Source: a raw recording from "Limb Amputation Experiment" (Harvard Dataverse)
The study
The authors implant a window in the dorsal thorax of adult flies so the same ventral nerve cord can be imaged for many days. In this dataset, ten adult females, five intact controls and five with the left front leg amputated, were imaged about daily.

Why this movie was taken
It is one of the five amputated flies (Act88F-Rpr/+; iav-Gal4/UAS-GFP). White is GFP in axons of chordotonal (proprioceptive) sensory neurons in the front-leg (T1) region; it reports structure, not activity. The left front leg was cut at the thorax-coxa joint after frame 1, on day 2 just before that day's stack (exact time unknown). There are 15 frames, about one per day over 14.0 days, under CO2. Each is a standard-deviation projection of 101 two-photon planes 1 µm apart, aligned between days, so depth is lost. Field 272 x 181 µm, 0.472 µm per pixel; inferred orientation is anterior up, fly's left on image left. Contrast and gain are fixed, with no bleach correction. Daily remounting, bleaching and optical access can change brightness or apparent shape, even on one side. Black margins are outside the field.

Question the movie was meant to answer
What happens, if anything, to the labelled sensory axons in the nerve cord over the days after a front leg is removed?

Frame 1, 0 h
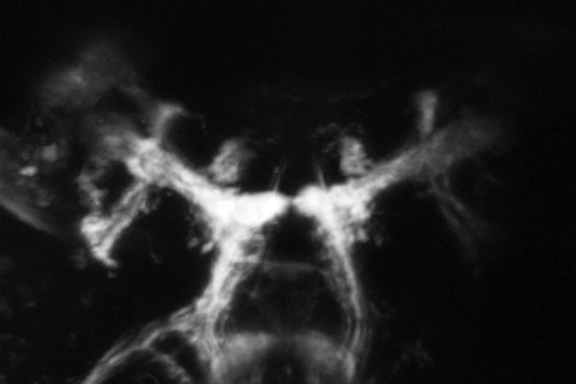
The labelled cells are chordotonal neurons, stretch and vibration receptors that tell the fly how its legs are positioned and moving. From other work, most front-leg chordotonal somata lie in the leg, largely in the femoral chordotonal organ, and their axons run through the leg nerve into the T1 neuromere, where they synapse on circuits controlling posture and walking. Amputation at the thorax-coxa joint will therefore cut these axons off from their somata. The experiment asks whether the orphaned central portions persist, or fragment and are cleared, as in Wallerian degeneration, where glia engulf the debris. The uncut right side is an internal comparison.

At this point both legs are intact, and so is the projection: on each side a continuous oblique bundle runs inward to a dense medial terminal field, the two nearly meeting at the midline. Fibrous longitudinal tracts continue posteriorly, and a left lateral bundle joins them; these probably include chordotonal axons from other appendages, which could survive the cut. Smaller anterior patches flank the midline.

The left bundle is already broader and brighter than the right, probably from tilt or optical access, so later loss must be judged against this baseline. GFP shows the axons' structure, not whether they are firing.

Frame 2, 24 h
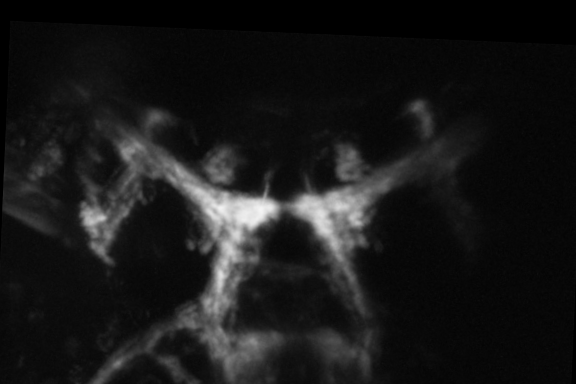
The left front-leg axons have now been cut off from their somata, yet their central portions still look structurally intact. The left bundle runs unbroken from the nerve entry to the medial terminal field, with fine strands still visible along it and no beading or gaps. The stack was taken shortly after amputation, so this is probably the latent phase of injury. In other fly neurons, severed axons hold together for hours while the labile NAD⁺-making enzyme NMNAT runs down, before dSarm activation and Axundead drive fragmentation. Already-made GFP would keep filling the stumps meanwhile, so signal here does not mean that the axons are healthy or still carrying leg information.

The whole projection is dimmer, including the uncut right bundle, its side branch and the posterior tracts. A loss shared by both sides is better explained by optical access or bleaching than by degeneration. The left side remains the brighter one, so no injury-specific loss is visible yet.

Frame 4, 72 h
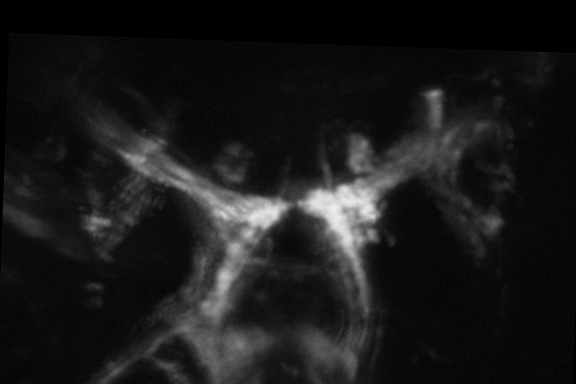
The severed axons have begun to lose their central terminals, two days after the cut, although the bundle has not collapsed. The left anterior patch, which matched its right partner through 48 h, now has about a third of the right's signal. A short stub near the left nerve entry has all but gone while its right counterpart stands out, the lobules along the lateral edge of the left terminal field have disappeared, and the left side branch is thinner and grainy. Fragmentation followed by glial engulfment would produce this. The grain itself is weak evidence, because the uncut right branch is speckled too.

The uncut right side has roughly doubled since 48 h, with a side branch and fine posterior strands appearing. Intact axons are unlikely to have grown these in a day, so optical access has shifted rightward and exaggerates the reversal. It does not easily explain the selective left loss: in intact flies from the same experiment, the left patch and stub persist at this age.

After a similar front-leg cut, severed taste axons vanish from this neuromere within 48 h [PMC5565368]. The continuous left bundle therefore suggests slower breakdown, uncleared remnants or uncut fibres sharing the path.

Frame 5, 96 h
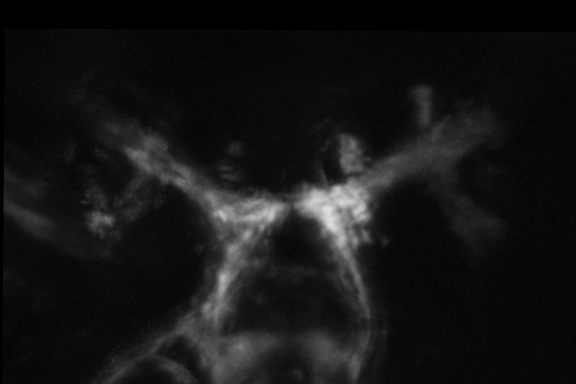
The severed left axons keep losing terminals, three days after the cut. The left anterior patch has shrunk to a few specks with about a sixth of the right's signal, down from a third a day earlier, and the terminal field has thinned from a dense wedge beside the midline to a patchy band. The stub near the left nerve entry remains a trace, and the left side branch is fainter still. The right terminal field dims by about a quarter but keeps its dense lobules, and its patch and stub remain distinct, so overall dimming does not easily explain the left-sided loss.

Fragmenting axons with partly cleared debris would look like this. In this nerve cord, ensheathing glia clear cut sensory axons through the receptor Draper [PMC5565368], but glia are unlabelled here, so neither step is seen directly.

The loss is uneven. The left bundle is dimmer and coarser near the nerve entry, yet fine strands still run along it toward the midline, and the left posterior tract stays continuous, consistent with uncut axons from other appendages. The uncut right side branch has blurred since 72 h, probably through optics, so fine texture is a poor guide to breakdown here.

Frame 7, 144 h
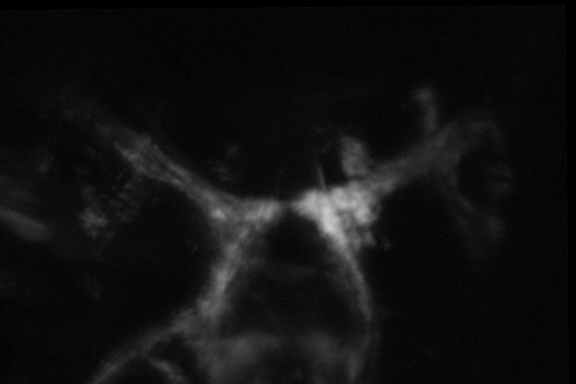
The severed left projection now carries a clear partial deficit, five days after the cut: terminals are depleted while the bundle persists. Both sides brightened at 120 h and dimmed by 144 h, a swing that is probably optical. Through it the left anterior patch stayed at only about a tenth to a sixth of the right's signal, so little of it is left to lose. Such a lasting absence fits terminals that have fragmented and been cleared, and intact flies from the same experiment show no comparable left-sided loss.

The left terminal field is a narrow, dim band with about half the right's signal, down from about four fifths at 96 and 120 h, while the right keeps its dense lobules. Part of this latest drop may be optical, because the left posterior tract and the right bundle also dim, but the left field falls more than either.

The left bundle looks slimmer, with fine continuous strands still running along it. They may be slowly degenerating axons or uncut fibres from chordotonal neurons outside the removed leg. The left posterior tract also stays continuous, still consistent with spared axons.

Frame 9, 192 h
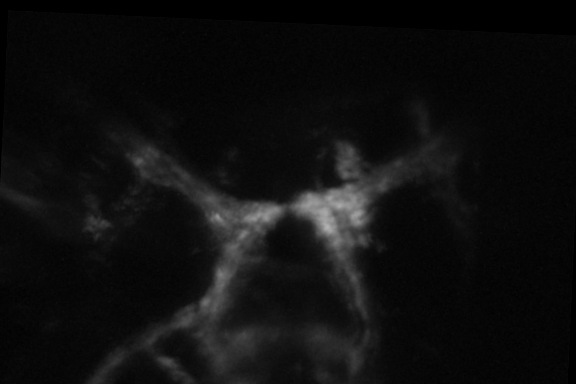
Seven days after the cut, the severed left projection is holding rather than continuing to shrink. Its medial terminal field is about as wide and bright as at 144 h, and the feeding bundle still reaches it without a break; its strands were clear at 168 h and are blurrier now, probably from focus. The uncut right terminal field has dimmed meanwhile, raising the left from about half to seven tenths of the right's signal. Because intact axons should not be degenerating, that probably reflects optical access, and it shows how far this ratio can shift without injury.

The steadier deficit is the left anterior patch, still a trace at about a tenth of its solid right counterpart, consistent with early loss of some terminals. Most of the measurable loss thus came in the first days after the cut.

Severed front-leg taste axons are gone from this neuromere within two days [PMC5565368]. The left bundle has outlasted that by far and thus probably includes uncut fibres from outside the leg, though slow-degenerating axons or uncleared GFP-filled remnants remain possible.

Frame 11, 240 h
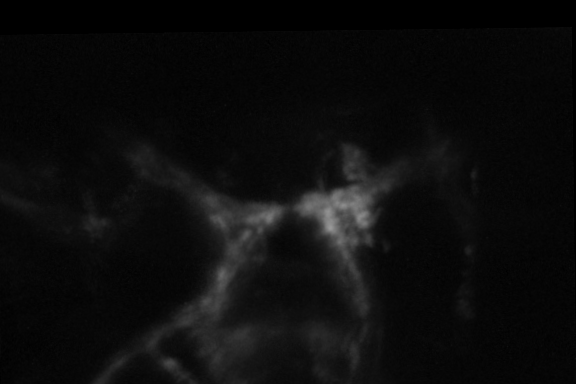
Nine days after the cut, the severed left projection shows no clear further loss. The left bundle still reaches the midline unbroken, though blurred, and its terminal field remains a narrow band. It dims over these two days, but so do the uncut right bundle and the posterior tracts, so shared optical loss or bleaching explains this better than renewed degeneration.

The right terminal field keeps its compact lobules while the left has none comparable, so the asymmetry outlasts the dimming, consistent with an earlier partial loss of leg terminals. The left anterior patch has almost vanished, but it was already near the detection limit, so this adds little evidence of continuing clearance.

Puncta now appear along the lateral region on the uncut right side, probably a side branch coming back into view, which again shows that puncta alone do not mark fragmentation. Persistence this long modestly favours spared fibres in the left bundle, but durable GFP-filled stumps would look the same.

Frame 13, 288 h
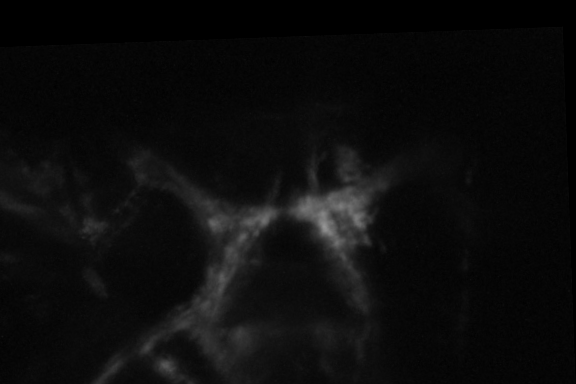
Eleven days after the cut, the left projection is still stable, and its partial deficit looks like real loss of leg terminals rather than a viewing effect. At 264 h the right bundle and its lateral puncta brightened. By 288 h they had faded while the left lateral bundle and a beaded side strand came into view, so access has probably tilted toward the left. Even so, the left terminal field stays a narrow band without the right's lobules, and the left anterior patch is undetectable, though a lateral gain need not extend to the midline.

The left bundle remains unbroken, again fitting spared fibres or long-lasting GFP-filled stumps. The side strand is only a thin remnant of the thick branch present before the cut, at under a tenth of its starting signal even in this favourable view. In intact flies from the same experiment the corresponding branch stays thick and continuous at this age, so optics changes how well the strand shows but the branch has probably lost axons. Its beads could be remnants or varicosities of survivors.

Thin processes run anteriorly on both sides of the midline, probably ascending axons. Both were already visible at 0 h and 24 h, so they are a view returning, not injury-induced sprouting.

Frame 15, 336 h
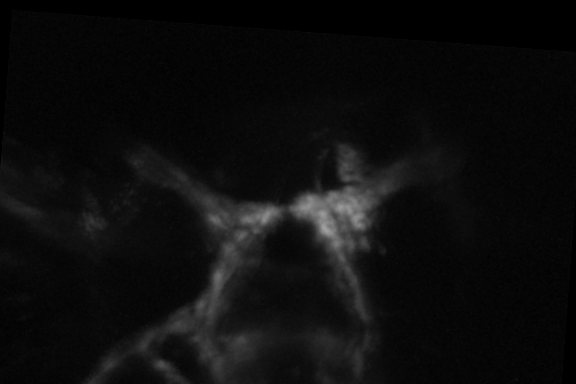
Thirteen days after the cut, the severed left projection has settled into a partial, stable deficit. Optical access swung toward the right at 312 h, bringing a forked right side branch into view, then back toward the left, where the lateral bundle and beaded strand reappeared. Through both swings the left terminal field remained a narrow band without the right's dense lobules, and the left anterior patch stayed undetectable. Two intact flies imaged over the same period keep their left patch and side branch, and their left field does not lose ground to the right. Early loss of leg terminals is therefore much likelier than tilt, with fragmentation and glial clearance the probable mechanism.

The left bundle still reaches the midline unbroken, and the posterior tract continues. Front-leg taste axons cut in the same way disappear from this neuromere within two days [PMC5565368], so uncut chordotonal axons probably contribute, although durable GFP-filled stumps remain possible. Three other amputated flies also keep a left bundle, so this persistence is not peculiar to one animal. No regrowth is evident. Of the thin anterior processes, only the right is still faintly visible, probably through focus.

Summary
Chordotonal neurons report leg position, movement and vibration. From other work, most front-leg somata lie in the leg and their axons terminate in the T1 neuromere, so amputation should orphan the central portions. At 0 h, paired bundles fed dense medial terminal fields, with matching anterior patches and a short stub near each nerve entry. At 24 h, shortly after the cut, the left projection remained structurally intact, and through 48 h the two patches matched. By 72 h the left patch had fallen to about a third of the right, the left stub was nearly gone and the lateral lobules of the left terminal field had disappeared. By 96 h the patch was a few specks and the field a patchy band. Fragmentation and glial clearance probably caused this, although neither was seen directly. From 144 to 336 h, the left bundle and a narrow terminal band persisted without clear further loss relative to the right, and the patch became undetectable by about 240-288 h. The right side kept its lobulated field and patch, while the left posterior tract continued, consistent with axons from uncut appendages. Both sides dimmed greatly overall, and their relative brightness shifted, probably through bleaching and optical access.

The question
Largely answered. After amputation, the left projection lost part of its terminal labelling, mostly between 48 and 96 h, about one to three days after the cut, and did not visibly recover by 336 h. The clearest evidence is the anterior patch: the left-to-right signal was about 1 through 48 h, 0.36 at 72 h, 0.16 at 96 h and about 0.1 from 144 h, while the right patch persisted. The left side branch shrank to a thin beaded remnant. Optical bias is an unlikely explanation: two intact flies kept about half or more of their left patch signal to day 14, while this fly and three other amputated flies kept less than a tenth. This fits degeneration of severed axons, but surviving labelling could be uncut fibres, slowly degenerating axons or uncleared remnants, and projections without depth cannot separate these.

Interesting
The left anterior patch disappears while the nearby bundle persists. The patch may hold terminals of one leg-derived subtype, and the bundle mixed axons. I am fairly confident of the uneven loss, because it recurs across amputated flies, and less of its cause; subtype-specific drivers and the original depth stacks would test it.

The left bundle remains continuous 13 days after the cut, and does so in the other amputated flies too. By contrast, front-leg taste axons cut beside the thorax leave no visible trace in this neuromere after 48 h [PMC5565368]. Spared fibres are my leading guess, with slow degeneration or poor clearance possible. Labelling only front-leg neurons would separate these. If severed axons do persist, dSarm loss or Draper knockdown would help distinguish blocked breakdown from failed clearance.

Neither right-sided nor spared axons visibly refill the reduced left field. The thin anterior processes seen at 288 h were already present at 0 h, so they are not evidence of sprouting. This suggests limited large-scale structural compensation, with low to moderate confidence because fine growth could be missed. Sparse labelling with presynaptic markers, alongside walking assays, could reveal smaller rewiring.

